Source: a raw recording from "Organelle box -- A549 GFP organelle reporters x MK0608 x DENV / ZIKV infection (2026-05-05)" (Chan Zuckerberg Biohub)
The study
Live A549 human lung adenocarcinoma cells carry one GFP organelle marker and one mCherry virus reporter. Wells are uninfected or infected with the matching virus (dengue or Zika), with the viral replication inhibitor MK0608 or its solvent DMSO. Cells are imaged in 3D every 6 h on a spinning-disk confocal.

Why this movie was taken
It is one of 16 fields of the uninfected, DMSO (vehicle) well, a control for the MK0608 and Zika wells. It was not picked for any event. Top left: GFP-G3BP1, a stress granule marker (maximum projection, possibly not the full cell depth). Top right: label-free phase, one plane. Bottom left: mCherry pAL17, a Zika translocation sensor; from general knowledge, such sensors are anchored in the endoplasmic reticulum and move into the nucleus when the viral protease cuts them. Bottom right: merge, GFP green, mCherry magenta. Four frames, at 0, 6, 12 and 18 h after the first; 0.353 µm per pixel. Fluorescence has gamma 0.7 and fixed contrast, and the brightest parts can saturate. Bleaching, drift and focus are uncorrected. Cells may move, divide or detach unseen between frames.

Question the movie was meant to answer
Without virus or drug, how are G3BP1 and the sensor distributed in these cells, and does this, or the cells themselves, change over 18 h?

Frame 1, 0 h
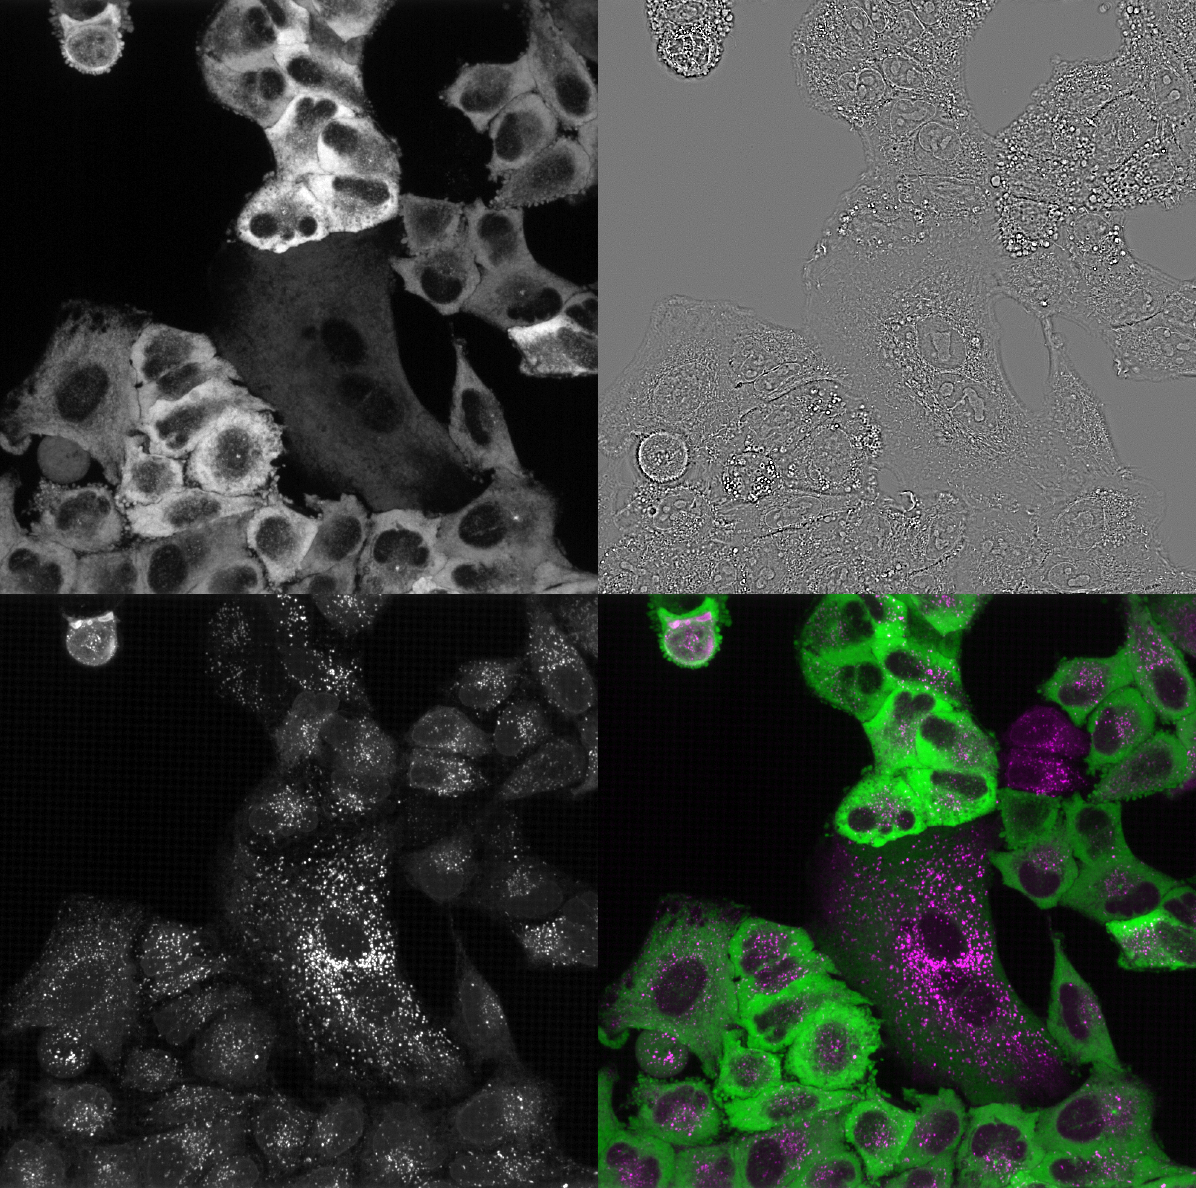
These are A549 lung carcinoma cells growing as adherent islands with bare substrate between them. G3BP1 is an RNA-binding protein that normally stays dissolved in the cytoplasm. When stress halts translation, it condenses with the released mRNA into stress granules, and Zika virus is reported to block their assembly under arsenite stress (PMC6613768). The sensor should stay tethered to the ER until a Zika protease cuts it and its mCherry enters the nucleus. With no virus or drug here, the field tests whether either reporter shifts on its own.

At the start the cells look unstressed by this measure: G3BP1 fills the cytoplasm and spares the nuclei, with only a rare speck in a few cells. Its level varies widely between neighbours, and two adjoining cells carry sensor but almost no G3BP1, so expression is heterogeneous. The sensor is mostly punctate and clustered near nuclei, with a faint rim around some nuclei that fits a small pool in the ER-linked nuclear envelope. The puncta may be lysosomes, since mCherry resists acid quenching and persists there (PMC3931630), but no marker confirms that. The sensor does not fill the nuclei of a very large, flat cell, which has one oval nucleus, one cleft nucleus and a micronucleus; in smaller cells, projection of overlying cytoplasm makes faint nuclear haze hard to judge. Lobed or multiple nuclei in several cells suggest past division errors. One smooth, round cell has G3BP1 throughout and no dark nucleus, so it is probably in mitosis, although no chromosome plate is visible and a loosely attached or dying cell is possible.

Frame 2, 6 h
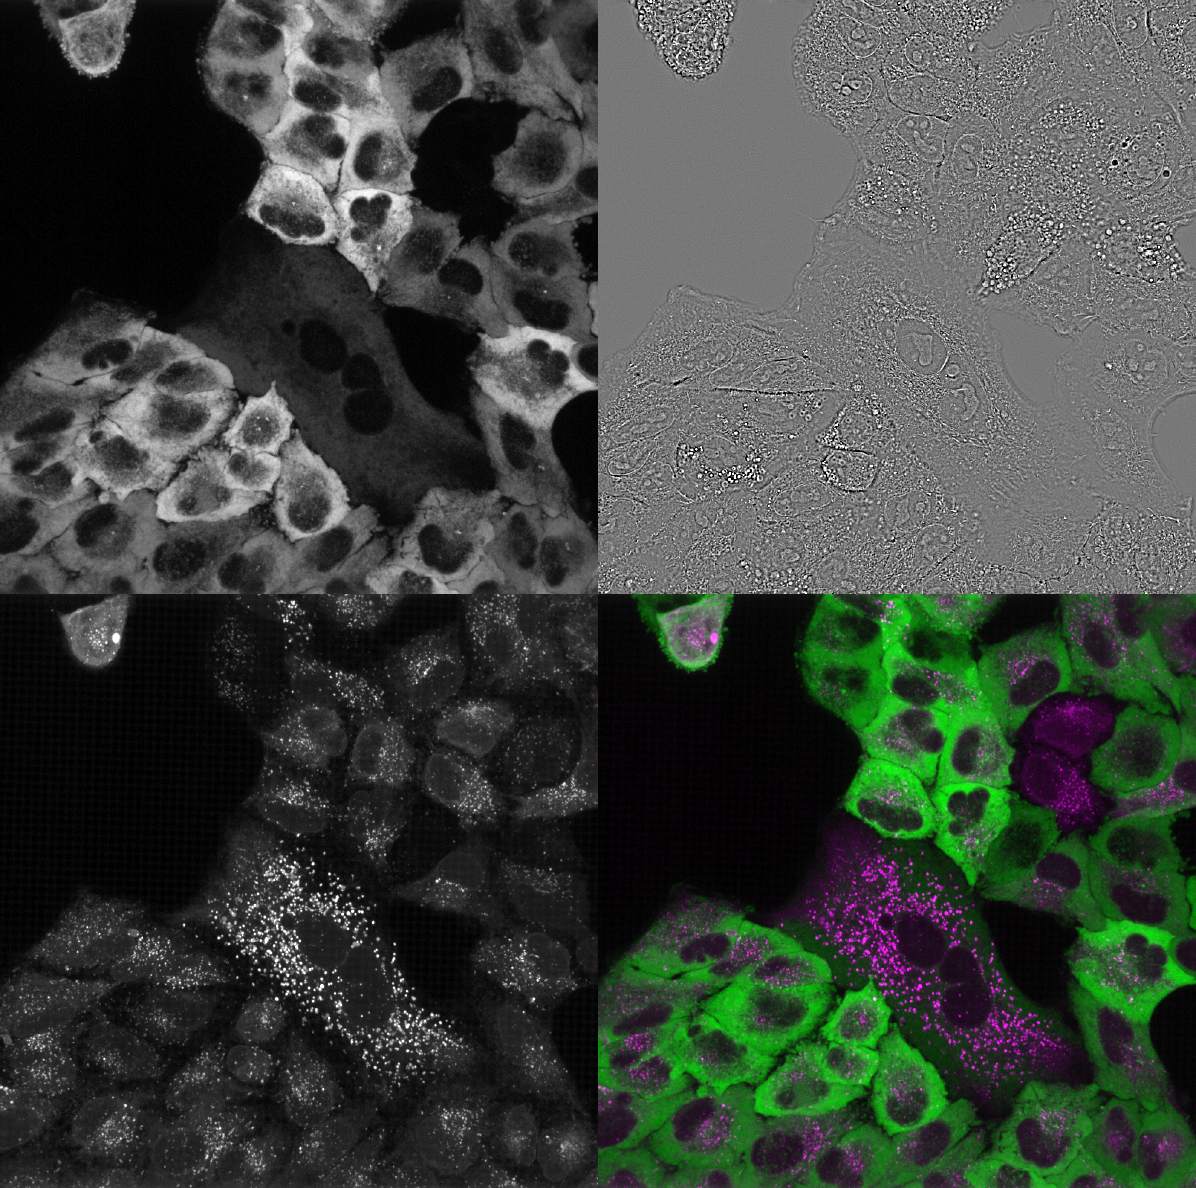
The epithelial islands are spreading and rearranging without stress or a sensor response. Bare substrate falls from about a third of the field to about a quarter as cells move in, probably by lamellipodial crawling. The giant cell, which already touched the islands around it, keeps those contacts. Some bright neighbours have shifted too far to trace individually across six hours, so any divisions go uncounted; the round, probably mitotic cell is no longer there, and may have divided and flattened or detached.

G3BP1 stays diffuse and excluded from nuclei, with only rare specks, so vehicle and imaging have not triggered widespread stress granules. The two G3BP1-poor cells persist as a pair, which favours stable low expression over a passing dip.

In the giant cell, sensor puncta no longer crowd between the nuclei but spread out to both sides, probably carried along microtubules as endosomes or lysosomes would be. Its nuclei hold only a faint haze. The G3BP1-poor pair shows nuclear haze with a brighter rim, as nuclear envelope and ER above and below would give in projection, so it is not evidence of cleavage. Across the cells that could be outlined, nuclear sensor stays close to the level in the surrounding cytoplasm, as at 0 h.

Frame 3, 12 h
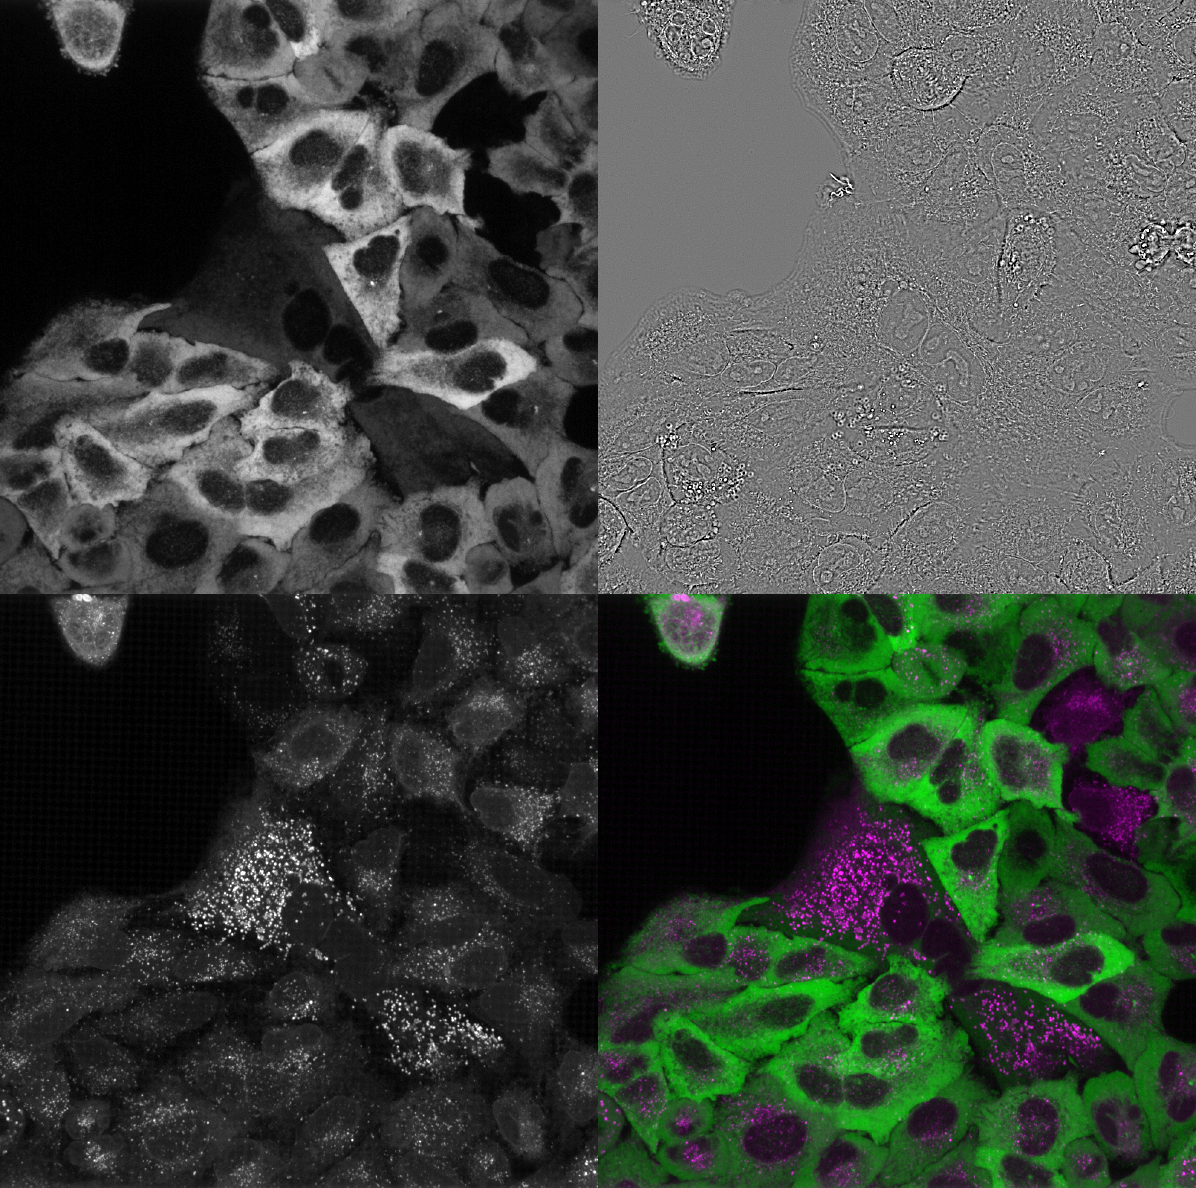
Neighbours are overrunning the middle of the giant cell while its two ends become separate lobes, and the bare gap along its flank has closed. The lobes are still joined: the cleft nucleus lies inside the waist, mostly hidden in the G3BP1 image by bright neighbours but clear by phase and sensor, and it reaches almost to the far lobe. The bridge must be at least as wide as that nucleus, roughly 20 µm, so much of the apparent pinch is overlap. Cytokinesis is unlikely, since both nuclei keep smooth outlines and nucleoli and neither has segregated into the far lobe. Probably opposite leading edges pull on the substrate while neighbours climb over or squeeze the middle. The puncta have been left mainly in the two lobes, and the nuclei hold only faint haze, so uncleaved sensor remains the best reading.

A neighbouring cell is in metaphase: it has rounded up, G3BP1 fills it except for a narrow plate of chromosomes, and sensor puncta surround the cleared centre. The nuclear envelope is gone in such a cell, so G3BP1 in former nuclear space is mitotic and not a stress response. A blebbing doublet at the edge of the field may be finishing division or dying.

The G3BP1-poor pair has separated yet both cells remain low, strengthening the case for stable expression differences. A lobed-nucleus neighbour again has a bright speck beside its nucleus, perhaps a lasting aggregate, while crowding and reshaping bring no widespread stress granules.

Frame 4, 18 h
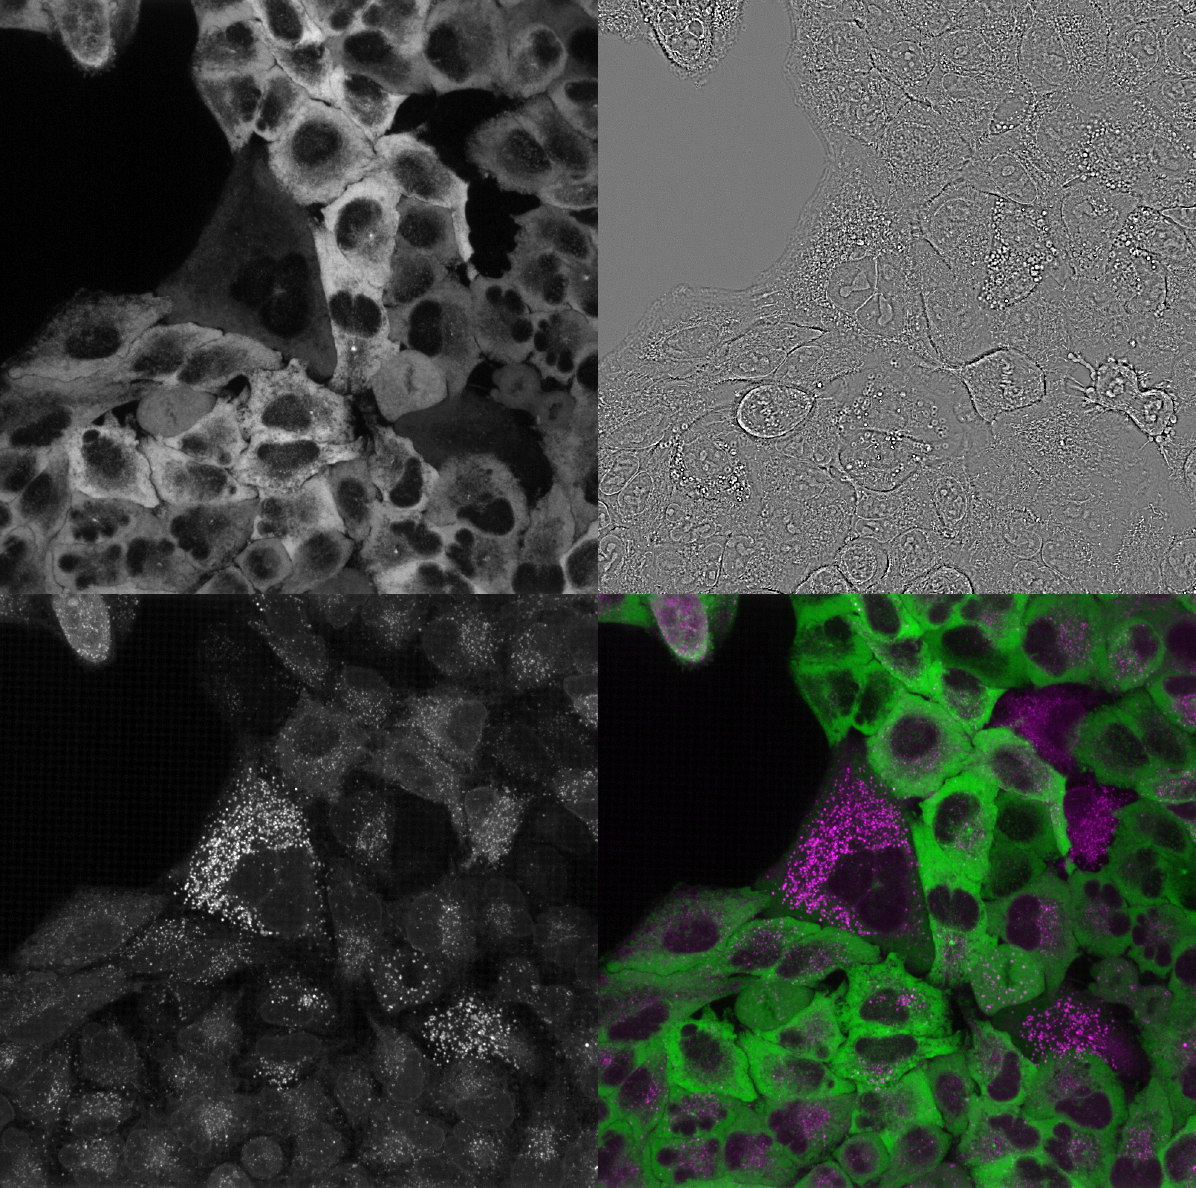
The giant cell has probably broken in two. Bright neighbours and a mitotic cell now occupy the former waist, leaving a compact triangular body with all the nuclei and, about 25 µm away, a far piece with sensor puncta but no visible nucleus. The sensor image showed the bridge through overlying neighbours at 12 h but shows none now, which strengthens the case for separation, though a thin hidden tether remains possible. The cleft nucleus has withdrawn from the waist to lie against its partner, suggesting that tension there has relaxed. Retained puncta and diffuse G3BP1 show that the far piece has not yet disintegrated; without a nucleus it would be living on inherited mRNA and protein.

Division continues: in two rounded cells G3BP1 fills the whole cell except a narrow central bar, with a chromosome plate visible by phase, as at metaphase. A nearby blebbing pair, joined at a waist with condensed material in each half, is probably completing division, although dying cells could look similar. Lobed nuclei look more common, though uncounted, perhaps reflecting faulty divisions.

Elsewhere G3BP1 stays diffuse with isolated specks, including the one beside the same lobed nucleus. The low pair stays low. Nuclear sensor remains close to the surrounding cytoplasmic level, as at 0 h, and bare substrate is down to about 17% of the field, giving a spreading, dividing but largely unstressed baseline.

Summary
G3BP1 normally stays dissolved in the cytoplasm and condenses into stress granules when translation stalls. The sensor should stay on ER membranes until a viral protease frees its mCherry to enter the nucleus. In these uninfected A549 cells neither switch visibly operates, while the islands keep remodelling. At 0 h G3BP1 is cytoplasmic and varies in level between neighbours, and the sensor is mainly punctate. By 6 h cells have spread into bare substrate, and the giant cell's puncta have moved out from between its nuclei. By 12 h neighbours overrun that cell's middle and two lobes form, still joined through a waist that holds its cleft nucleus. At 18 h that nucleus has withdrawn and the pieces look separate, the far one without a visible nucleus. One cell at 12 h and two at 18 h are in metaphase, with a chromosome bar that excludes G3BP1, so its entry into nuclear space there reflects nuclear envelope breakdown. Two G3BP1-poor cells stay low throughout. Bare substrate falls from about 34% to 17% of the field, and the population appears to be proliferating and largely unstressed.

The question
The movie answers this largely. All four frames show diffuse, nucleus-sparing G3BP1 with rare specks, plus punctate cytoplasmic sensor. The median ratio of nuclear to surrounding sensor stays at about 1.1 from 0 to 18 h, in the nuclei that could be outlined. Both reporters do respond elsewhere in this dataset: in two Zika-infected fields the ratio climbs from about 1 to 2.0 and 4.5, and bright G3BP1 foci rise from about 30 to roughly 400 per field, against 25 falling to 12 here. Whether those foci are true stress granules is not tested. The cells themselves change: islands spread and rearrange (0 to 18 h), the giant cell is overrun and then probably severed (12 to 18 h), and mitosis is clear at 12 and 18 h. Projection haze limits judgement of the sensor in individual small nuclei, and G3BP1 dims somewhat in the brightest cells, perhaps from bleaching. Six-hour gaps would miss brief stress granules and most divisions. Every cell here received vehicle and light, so their effects cannot be separated.

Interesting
The giant cell may have shed an enucleate piece that still holds sensor puncta at 18 h. A nucleus sat in the bridge at 12 h, so the nuclei must have pulled back before or as it broke. Separation is probable, but neighbours could hide a tether. Membrane-labelled imaging every few minutes, with a DNA dye and photobleaching across the waist, would test continuity; longer imaging would test survival.

Lobed or multiple nuclei occur throughout and seem commoner at 18 h, though I did not count them. They also occur in other uninfected fields of the same well. They could reflect failed divisions, A549 genome instability, or reporter or light stress. Confidence in the shapes is high, in the cause low. Lineage tracking with labelled histones, comparing parental, untreated and unilluminated cells, would separate these.

The sensor sits largely in puncta, brightest in the giant cell, with only a faint rim at some nuclei rather than an obvious ER network. The puncta may be lysosomes, where mCherry is known to keep its fluorescence (PMC3931630), which would make their brightness a poor measure of intact sensor. Confidence is moderate. LAMP1 and ER co-labelling, plus blots for mCherry fragments, would test this.

